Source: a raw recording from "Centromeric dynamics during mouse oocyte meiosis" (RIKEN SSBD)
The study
Confocal time-lapses of mouse oocytes in meiosis, on SUMO, PIAS ligases, Sgo2 and PP2A at centromeres, and on centromeric cohesion.

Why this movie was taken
It is one of a set of oocytes expressing different tagged SUMO-pathway constructs (SUMO2, SUMO3, UBC9). Going by the folder name, this oocyte expresses SUMO2 in its non-conjugatable (ga) form; the set also has conjugatable (gg) forms. Green is the tagged SUMO; magenta is not named for this set and is probably H2B-mCherry (chromosomes). It is one of two recordings in the session, probably consecutive parts. Each frame is a maximum projection of 10 planes 2.7 µm apart, so depth is lost. 112 frames, about 6.62 min apart, 0 to 734.4 min; time zero is the start of recording and the meiotic stage then is not recorded. 0.085 µm per pixel, field 30 µm. One frame is missing and black. Whole-field jumps are probably microscope re-centring. Images are smoothed, gamma 0.8, with one fixed contrast per channel for this movie, so a weak channel may show mostly background; bleaching is uncorrected. It was not selected for its content and may be uneventful.

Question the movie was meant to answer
Where is the green signal relative to the magenta signal, and do the distribution or level of green and the arrangement of magenta change over time?

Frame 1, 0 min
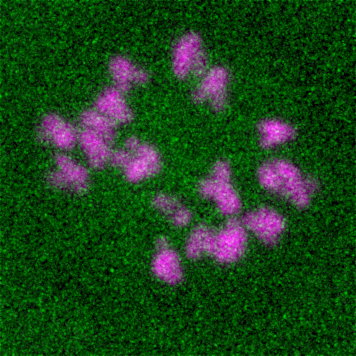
This mouse oocyte is in meiosis I, most likely early prometaphase, after nuclear envelope breakdown and before its chromosomes line up. The presumed H2B-mCherry label shows compact, separate bodies, several of them lobed or bent as expected of bivalents (homologue pairs held together by crossovers and arm cohesion). A mouse oocyte has 20; fewer can be told apart here because the projection overlaps them. They lie scattered around a fairly open centre, with no metaphase plate. In mouse oocytes generally, microtubules organise around the chromosomes without centrosomes, build a bipolar spindle over hours and align the bivalents; separase then cleaves arm cohesin, while Sgo2-PP2A protects centromeric cohesin until meiosis II.

SUMO2 normally joins target proteins through its C-terminal diglycine. The ga form should be unable to do so, making it a control for whether any chromosomal or centromeric SUMO signal needs conjugation. The tagged SUMO2 forms no centromere-like foci and no sharp nuclear boundary, but it is not even: it is higher in a broad region, roughly 18 µm across, among the chromosomes than in the cytoplasm just outside. It is no higher over the chromosomes than between them, which fits a freely diffusing, unconjugated pool. That pool may be left over from the nucleus, or may fill an organelle-poor zone where the spindle forms; in mouse oocytes, ER-like vesicles and then mitochondria encircle the meiosis I spindle (PMC6959240). The signal is weak and grainy, so faint binding could be hidden.

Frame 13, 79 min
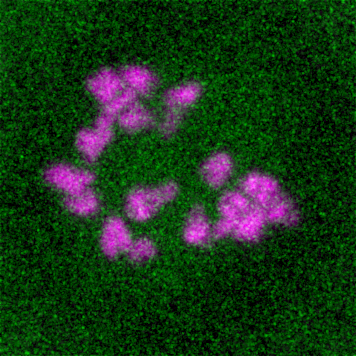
The bivalents are still in prometaphase, being moved and regrouped without yet forming a plate. Over the first 50 minutes or so, neighbours on one side drew together into a tight cluster that persists, while those opposite bunched up and then spread again into a loose arc. Between these groups the set flattened until about 40 min, to roughly twice as long as wide, with a few bivalents lying across the middle; it has since rounded up and the centre has opened again. A bivalent that had stayed apart has now moved close to the tight cluster. This fits the belt stage known from other mouse oocytes, when chromosomes are pushed to the surface of a growing microtubule mass and slide along it before stable kinetochore attachment. Microtubules are unlabelled here, so that cause is inferred, and projection may exaggerate the clustering.

Non-conjugatable SUMO2 still forms no centromeric foci and does not outline the crowded chromosomes, as expected if it remains diffuse. Its level falls slowly over the whole field, probably partly by bleaching, but its central excess persists and stands out more against the cytoplasm just outside the set. Uniform bleaching would not make such a pattern, so a distinct zone around the chromosomes, holding more soluble protein, is likelier.

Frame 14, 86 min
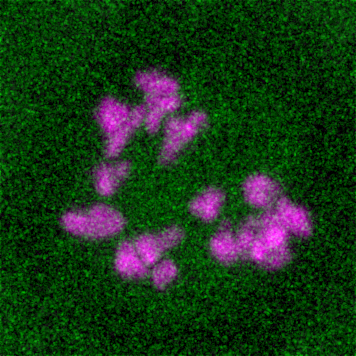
The bivalents are still in prometaphase, and neighbours have changed places within a single 7-minute interval. The whole set moved the same way, so that shared part is probably drift or re-centring; what remains is real rearrangement. The looser arc has split into separate elongated bodies, while two bivalents further round it now touch. In the tight cluster, a rounded bivalent now stands out at the edge facing the open centre. The bivalent beside that cluster appears to have moved about 2 µm away from it, although the two could be confused between frames.

Such local, uncoordinated moves fit bivalents sliding along microtubules with kinetochore attachments that form and release, though turning in depth could also change their outlines. The centre stays open and no plate is forming, so the cluster noted earlier is less stable than it seemed.

Non-conjugatable SUMO2 is unchanged, with no centromeric foci even on the isolated bivalents, where they would be easiest to see.

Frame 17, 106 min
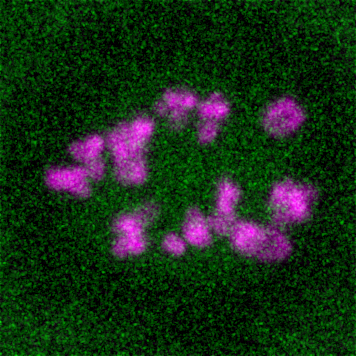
The bivalents have spread out of their two groups into a hollow oval around the open centre, so prometaphase is becoming more ordered without yet forming a plate. The tight cluster has broken up: the rounded bivalent left its edge first, moving about 3 µm within one 7-minute interval, and its former neighbours then strung out along one side of the oval. On the opposite side, bivalents keep separating and regrouping. Some of the final shift is shared by the whole set and is probably drift.

This layout strengthens the belt interpretation: microtubules probably fill the centre and hold the bivalents at their surface, while motors, including chromosome-bound kinesins, drive them apart along it. A ring flattened by projection could look much the same.

Non-conjugatable SUMO2 still forms no centromeric foci. Its excess inside the ring is now sharp, about half again as bright as the band just outside on this display scale, and the bivalents lie around its edge. Soluble protein filling an organelle-poor spindle region would explain this coincidence, which gives the belt reading some support from the protein channel.

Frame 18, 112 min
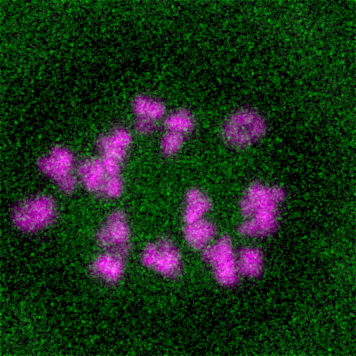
The bivalents keep loosening around the open centre, turning and sliding individually without forming a plate. Most of the roughly 3 µm displacement is shared and probably drift. Relative to their neighbours, the outermost bivalent has separated by about 1.5 µm from the one it touched, and two overlapping bodies on the far side have parted. Next to them, a small body and its neighbour have merged into one outline. A compact body and a faint partial outline beside it are now two distinct lobes; this could be a bivalent turning or two bivalents separating, and does not show homologues coming apart.

The isolated round bivalent has a dim middle, clearer now than when it first left the cluster, probably because it is a ring bivalent, with crossovers on both sides, turning face-on. Such turning suggests that many kinetochores still lack stable bipolar attachment.

Non-conjugatable SUMO2 still forms no centromeric foci. Its clear excess inside the ring over the surrounding band persists and has shifted with the chromosomes, supporting a soluble pool in the spindle region rather than uneven illumination.

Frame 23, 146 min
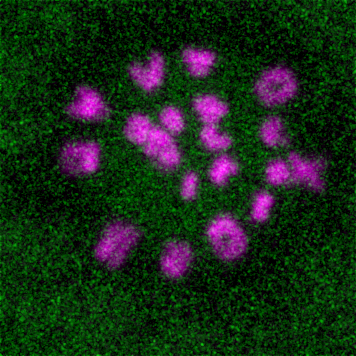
The bivalents have separated more completely and are no longer confined to a hollow oval, so prometaphase continues without a side-on plate. Roughly 19 or 20 bodies can now be distinguished, about the number expected for intact bivalents, which argues against homologues having separated. A small bivalent left a larger outer neighbour, widening their spacing by over 2 µm in one 7-minute interval, then held that distance. Others broke contact more gradually, while a few still touch in the middle.

This filled centre weakens the simple ring reading: the inner bivalents may lie on the near or far surface of a rounded microtubule mass, or may be entering it. The collapsed depth cannot decide. A second bivalent with a dim middle, probably another ring seen face-on, has emerged from a touching pair; its rounded form suggests it is not strongly stretched by opposing kinetochore pulls.

Non-conjugatable SUMO2 still forms no centromeric foci. Its excess among the chromosomes stays clear, about half again the level of the band outside on this display scale, and moves with them even as the overall signal declines.

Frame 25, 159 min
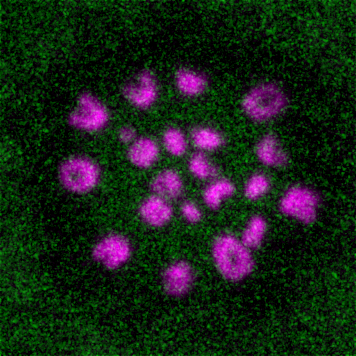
The bivalents are now sorted into an outer ring of about ten mostly larger bodies around a core of mostly smaller ones. About 20 can be counted, plus a faint fragment that is probably the tilted end of an inner neighbour. Allowing for a shared drift of nearly 2 µm, most moves are small: the elongated central group resolves into separate bivalents by 152 min, and a touching pair near the rim parts, while an inner bivalent comes up against a ring-shaped one.

This layout could be a belt on a rounded microtubule mass, or an early plate seen down the spindle axis; in other cells, larger chromosomes often lie at the edge of such a rosette. The earlier inference that rounded bivalents are unstretched is therefore unsafe, since tension along the viewing axis would be hidden. A third bivalent now shows a dim middle, so bivalents are still turning.

Non-conjugatable SUMO2 keeps a clear excess among the chromosomes, nearly twice the level of the surrounding band on this display scale; grains over them form no consistent foci.

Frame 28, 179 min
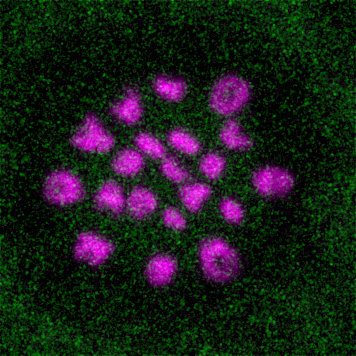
The bivalents now move more as one assembly, and the outer ring of ten around an inner ten keeps its neighbour order. By 172 min the outer bivalents have swung about 10° around the centre, beyond a shared drift; over the next 7 minutes the set narrows along one direction. A common microtubule scaffold probably carries them, although turning of the oocyte or tilt of the set could give the same motion. Lasting size order favours an early plate seen end-on, but a belt still fits.

Local moves continue: one inner bivalent travels nearly 3 µm toward the core relative to the rest, another leaves the ring-shaped bivalent it touched, and a touching pair swings around before nearly parting. The faint fragment nears the outer neighbour and may have become its new lobe, so assigning it to an inner bivalent was probably wrong. Twenty bodies argue that homologues remain paired.

Non-conjugatable SUMO2 keeps its clear excess among the chromosomes, without centromeric foci, while its overall level goes on falling.

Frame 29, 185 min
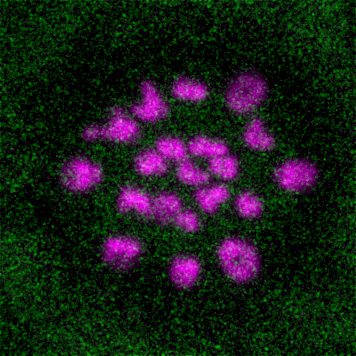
The bivalents keep their ring-and-core order, but the earlier common swing does not continue: after a shared drift of nearly 2 µm, the remaining moves have no consistent sense of rotation. The oocyte therefore still seems to be adjusting individual bivalents within a shared scaffold. In the core, two pairs close by about 1 µm each and now touch or overlap in projection, one of them extending an existing touching pair into a short row. Changing attachments or motor forces could bring them together, but so could tilting.

One outer bivalent now has a small lobe joined to its main body by a dim bridge, probably an end exposed by turning or stretched by kinetochore pull. A neighbouring bivalent also shows a clearer projection. Neither shows homologues separating, and about 20 bodies remain. The hole in the large ring bivalent is much less distinct, again consistent with turning.

Non-conjugatable SUMO2 is unchanged, without centromeric foci.

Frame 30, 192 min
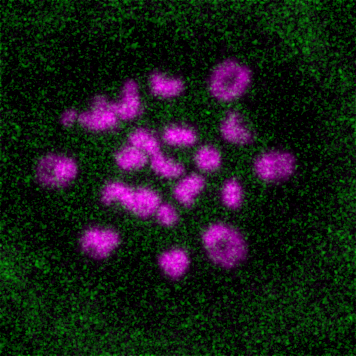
The bivalents keep their ring-and-core order within the shared scaffold, but the core pairings are still changing. After a shared drift of nearly 2 µm, one of the two pairs that had just closed has parted by about 1 µm, while the short row has stayed together and tightened. Such reversible contacts suggest neighbours jostling as microtubule and motor forces shift, rather than lasting links, though tilt could still contribute.

The hole in a large ring bivalent at the rim has returned, and an inner bivalent now looks narrower, so individual turning continues. Two outer bivalents have come into contact. The small lobe beside one of them is set off by a dimmer gap, yet travels with it; it is probably still joined by thin chromatin too faint to see, although a separate fragment cannot be excluded. The other bodies still number about 20, so there is no general separation of homologues.

Non-conjugatable SUMO2 is unchanged, without centromeric foci.

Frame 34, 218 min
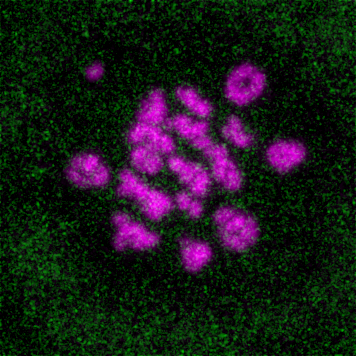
The bivalents are losing their clear ring-and-core order, probably because a plate seen nearly end-on is tilting into view. From 205 min, many inner bivalents lengthen along one shared diagonal, some showing two lobes, and the set narrows most along that diagonal, from about 15 to 13 µm. Tilt would do both, exposing bivalents stretched between opposing kinetochores along the spindle axis. This favours the plate over the belt reading, although bivalents aligning within a changing microtubule mass could look similar. Crowding and overlap in the core do not show homologues parting.

The small fragment leaves its outer neighbour after 198 min, widening their spacing from about 2 to 6 µm or more while that neighbour moves inward. My earlier view that it was still joined by thin chromatin now looks unlikely. It may be a small univalent or chromatin fragment lying off the plate, with tilt exaggerating its departure.

Non-conjugatable SUMO2 has no persistent centromeric foci, and its excess among the chromosomes is fading: the region inside the set is now only a little brighter than the band outside. Organelles moving in around the spindle could do this, as could the changed tilt or the falling signal.

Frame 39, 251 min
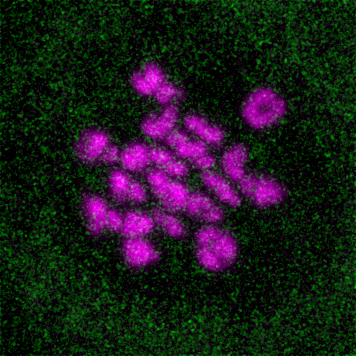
The bivalents are settling into a common orientation without forming an edge-on plate, so the oocyte is probably in late prometaphase or early metaphase I. The crowded core opens from about 232 min, and by 251 min most inner bivalents are separate, elongated and nearly parallel, several two-lobed. Opposing kinetochore pulls along a tilted spindle axis would give this. One outer bivalent slides gradually away from the large one beside it, widening their spacing from about 4 to over 6 µm, so positions are still adjusting.

The small outlying body stays faint to 245 min, then a full-sized, lobed body appears where it should be after the shared shift. It was therefore probably the edge of a bivalent lying mostly outside the imaged depth, not the univalent or fragment I suggested. Including it, the count is again about 20, so homologues appear still paired.

Non-conjugatable SUMO2 is without centromeric foci, and the excess it had among the chromosomes has gone: the set and the band around it are now equally dim, with more signal only in the cytoplasm farther out.

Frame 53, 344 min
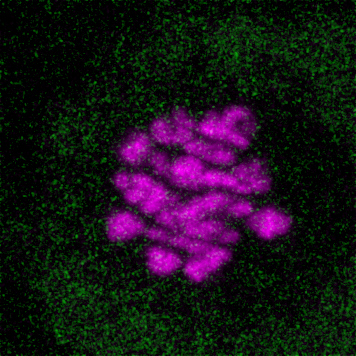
The oocyte is gathering its last outlying bivalents into the chromosome mass, so late prometaphase is moving toward metaphase I. The outlying lobed bivalent first drifts further off, to about 7 µm from its nearest neighbour at 265-271 min, then returns abruptly, moving about 5 µm relative to the mass in one 7-minute interval, and by 284 min is at the rim beside the ring bivalent, which also closes on the mass. Motors at kinetochores and on chromosome arms probably carry them in, though tilt could exaggerate these distances. One bivalent on another side swings out, in and out again, so its attachments may still be adjusting.

The inner bivalents crowd again by 265 min, so the open core at 251 min did not last. Their shared long axis turns by roughly 20° up to 284 min, which suggests the spindle rotated or tilted, and they then overlap in stacked, roughly parallel rows. This still fits an obliquely viewed plate, not an edge-on one. Overlap prevents a reliable count, but no homologue sets move apart.

Non-conjugatable SUMO2 still forms no centromeric foci. It is now lowest in and around the chromosome set and higher in a surrounding rim of cytoplasm, the reverse of early prometaphase, while its overall level goes on falling.

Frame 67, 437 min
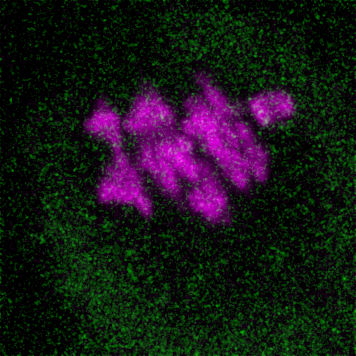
The bivalents are swinging round together and becoming more strongly stretched, as expected if the metaphase I spindle is turning while its plate comes closer to side view. Their shared long axis rotates nearly 50°, fastest between 404 and 423 min, and rim bivalents turn in the same sense, which favours rotation of the spindle or whole oocyte over separate slides. The set changes from about 15 by 15 µm to roughly 18 by 12 µm, and its bivalents have drawn-out ends that suggest opposing kinetochore pulls across the plate.

The outlying bivalent joins the mass by 357 min, but another then moves out, and the ring bivalent follows by 390 min. Both now sit near the two ends of the plate, so gathering was less complete than I suggested. By 437 min a thin strand bridges the outlying body and its neighbour; this could be stretched chromatin or overlap. No homologue sets part.

Non-conjugatable SUMO2 still forms no centromeric foci. Its signal reaches its lowest level of the recording so far at about 384-404 min, when the chromosomes sit in a dark zone with a brighter cytoplasmic rim, and then begins to recover, inside the set as well as around it. Organelles packed round the spindle could make the dark zone, but greater imaging depth could too.

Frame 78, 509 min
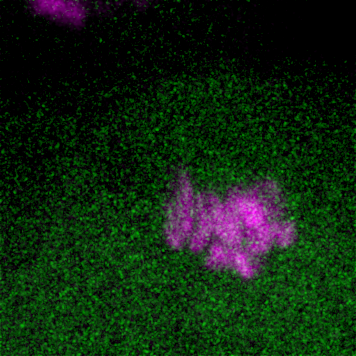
The oocyte has entered anaphase I: its homologues, paired at every earlier stage, parted between 483 and 490 min. Before that, the bivalents turned about 45° more, the outliers drew against the plate, and the bivalents became long, parallel streaks under opposing pulls. By 490 min two sets are already about 17 µm apart, and by 496 min more than 20 µm. So fast a split after hours of alignment fits APC/C activation freeing separase, which cleaves arm cohesin; Sgo2-PP2A should keep sister centromeres joined, but sisters are not resolved here.

At 490 min a long chromosome trails on each flank of the inner set. One has caught up by 496 min; the other lies alongside by 509 min as that set compacts. The other set crosses the cytoplasmic edge by 496-503 min into a zone almost without SUMO2 signal and is now mostly out of view, probably heading into the first polar body, although no membrane or furrow is labelled.

Non-conjugatable SUMO2 forms no narrow midzone band or centromeric foci. It is low between the sets at 490 min but fills that space broadly by 496 min, as a soluble pool in the lengthening spindle might. It looks brighter in the cytoplasm, perhaps from the changed view.

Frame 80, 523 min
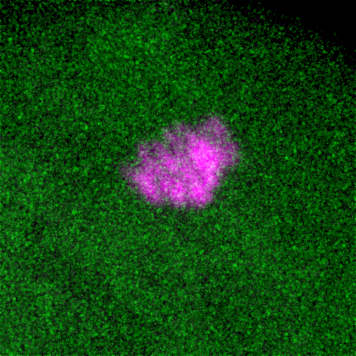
The egg-side homologue set is gathering into a tighter mass, as expected in late anaphase to telophase I once the spindle has carried the homologues apart. It shrinks from about 11 by 9 to 10 by 8 µm. The former laggard no longer stands out as a long streak by 516 min and has merged with its neighbours by 523 min, so it seems to have been recovered into this set. Presumed H2B brightens, which fits closer chromatin packing, but SUMO2 brightens too, so a better-centred imaging depth could contribute. The set and cytoplasmic edge shift together, mainly re-centring. The other set is out of view, so polar body extrusion cannot be checked.

Non-conjugatable SUMO2 stays diffuse, without chromosomal foci or a nucleus-like accumulation. A broad, faint excess lies roughly 11 µm from the chromosomes on the side facing the departed set and moves with them; soluble protein in the remaining spindle could explain it, though thicker cytoplasm could too.

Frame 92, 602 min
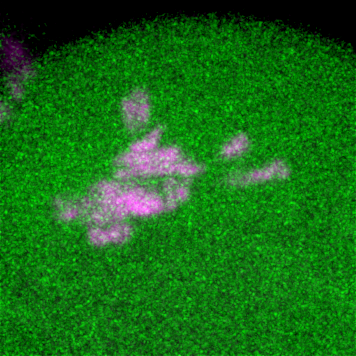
The oocyte has left telophase I and is probably in prometaphase II, with its chromosomes being moved individually again. Until 562 min the egg-side set stays compact, its dense edge facing away from the departed set and its looser fringe toward it, as expected if centromeres led and arms trailed. Between 562 and 576 min the set loosens and rod-like chromosomes swing out. By 589 min most form a row about 16 µm long with two rods projecting toward the cortex, but by 602 min this has become two clumps with several outliers. The row was therefore not a stable metaphase plate. A reassembling spindle could drive this, though tilt may contribute; whether the outliers are sister pairs or single chromatids is unresolved.

Chromatin at or just beyond the cytoplasmic edge, clearer from 589 min, is probably the departed set in the first polar body.

Non-conjugatable SUMO2 looks brighter throughout the cytoplasm, perhaps from accumulation or imaging depth, but forms no centromeric foci. Its broad excess toward the departed set has faded, compatible with spindle remnant loss.

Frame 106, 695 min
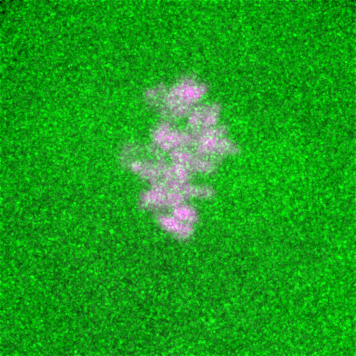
The oocyte has assembled a metaphase II plate, so the disorder at 602 min was prometaphase II. By 615 min the outlying rods have drawn against the main group, and by 635 min the chromosomes stack into a plate about 14 by 7 µm, several lying as parallel streaks across it. Microtubule capture and opposing pulls on sister kinetochores probably align them, with protected centromeric cohesin holding sisters together. The plate keeps its length but broadens to about 10 µm by 681 min, opening gaps between chromosomes; tilt is likelier than disassembly. One faint body stays on its flank from 648 min, so alignment may be incomplete. No sister sets part, compatible with the metaphase II arrest expected of unfertilised oocytes.

Non-conjugatable SUMO2 brightens steadily throughout, beginning while the cytoplasmic edge is still in view, so a shift of the field does not account for all of it. It is some 10% higher on both faces of the plate than beyond its two ends, which could be soluble protein in the new spindle, although the cortex lies near one end. It still forms no centromeric foci.

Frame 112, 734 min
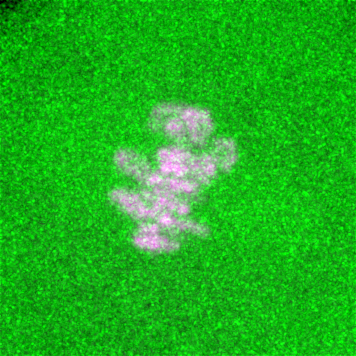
The oocyte holds its metaphase II plate to the end of the recording, about four hours after anaphase I, without parting sisters. This fits the arrest of unfertilised eggs, in which Emi2 is known to restrain APC/C. The plate stays about 13-14 µm long and 10-11 µm wide but is not static. Gaps open among its chromosomes at 708 min, largely close by 715 min, and several chromosomes then lie as parallel oblique streaks. Such reversible loosening fits spindle tilt plus small chromosome movements better than disassembly.

One rod projects from a flank throughout, changing angle between 715 and 721 min; a rounded body emerges above it by 728 min and remains partly apart. These could be arms or incompletely aligned chromosomes, and projection cannot decide. On the opposite flank, the earlier faint body may now be one of two full-sized chromosomes.

Non-conjugatable SUMO2 goes on brightening, by about a tenth, although the cytoplasmic edge has returned to view, weakening imaging position as its explanation. It stays a little higher on both faces of the plate, where the spindle should lie. It still forms no centromeric foci, as expected without conjugation, though faint binding could be hidden.

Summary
This mouse oocyte completed meiosis I and reached metaphase II. In prometaphase I, about 20 presumed H2B-labelled bivalents rearranged around an open centre (0-112 min), then formed a ring of mostly larger bodies around smaller ones (159-192 min). Microtubules and chromosome-bound motors probably drove this sorting, although neither is labelled. From 218 min the bivalents took on a shared orientation, and outliers came and went until about 437 min, when they were stretching as the set turned.

Homologues parted between 483 and 490 min. In mouse oocytes generally, separase cleaves arm cohesin at this point, while Sgo2-PP2A protects centromeric cohesin. The egg-side set compacted by 523 min, and the other probably entered the first polar body. The retained chromosomes loosened from 562-576 min, were disordered at 602 min and formed a metaphase II plate by 635 min. The plate persisted to 734 min without visible sister separation, as expected of arrest in an unfertilised egg.

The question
The movie answers this partly. Non-conjugatable SUMO2 shows no persistent centromeric foci and is not concentrated on the chromosomes over the space between them, but it is not uniform. From 0 to about 192 min it is clearly higher throughout the region holding the bivalents than just outside; this excess fades by 251 min, and the region is then darker than the cytoplasm around it until about 437 min. The separated bivalents at 146 and 192 min show the lack of foci best; 509 and 734 min extend it to anaphase I and metaphase II. Absence of foci fits a need for conjugation, but does not prove it: a conjugatable SUMO3 oocyte from the same set also shows no clear centromeric foci about two hours into its recording, although its contrast was set by a bright nucleus. A stage-matched SUMO2 gg oocyte is needed, and projection, noise and the lack of a centromere marker could hide weak binding. The signal falls from 0 to about 384-404 min, recovers from about 417 min, jumps between 509 and 516 min and rises steadily to 734 min. Chromosome arrangement clearly changes: scattered, ring-and-core, an obliquely viewed plate, two separated sets at 490-509 min, then a metaphase II plate.

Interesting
1. SUMO2 signal falls for over six hours and later rises strongly. The rise could reflect continued translation, slower turnover or the chromosomes' move toward the cortex, which changes imaging depth; two other SUMO2 ga oocytes also brighten around anaphase I. The label on the chromosomes changes far less, so depth alone seems insufficient. I am confident of the signal change, but not of a change in protein amount. Whole-oocyte stacks with a co-injected inert fluorescent protein, plus timed blots, would test it.

2. Larger bivalents mostly occupy the rim at 159-192 min. Outward forces on their longer arms could sort them by size before stable alignment. I am moderately sure of the order, but not of the cause, since tilt alters apparent size. Three-dimensional tracking with labelled microtubules, with and without inhibition of chromosome-arm kinesins, would test it.

3. SUMO2 fills the chromosome region as a disc, roughly 18 µm across at first, through early prometaphase I, and is again a little higher on both faces of the metaphase II plate. Two other SUMO2 ga oocytes show the early excess. An organelle-poor spindle region could hold more soluble protein; in mouse oocytes, ER-like vesicles and mitochondria encircle the spindle (PMC6959240). I am confident of the early excess, less so of the later one, and unsure of the cause. Inert GFP, organelle and tubulin markers, and photobleaching could separate volume exclusion from binding.

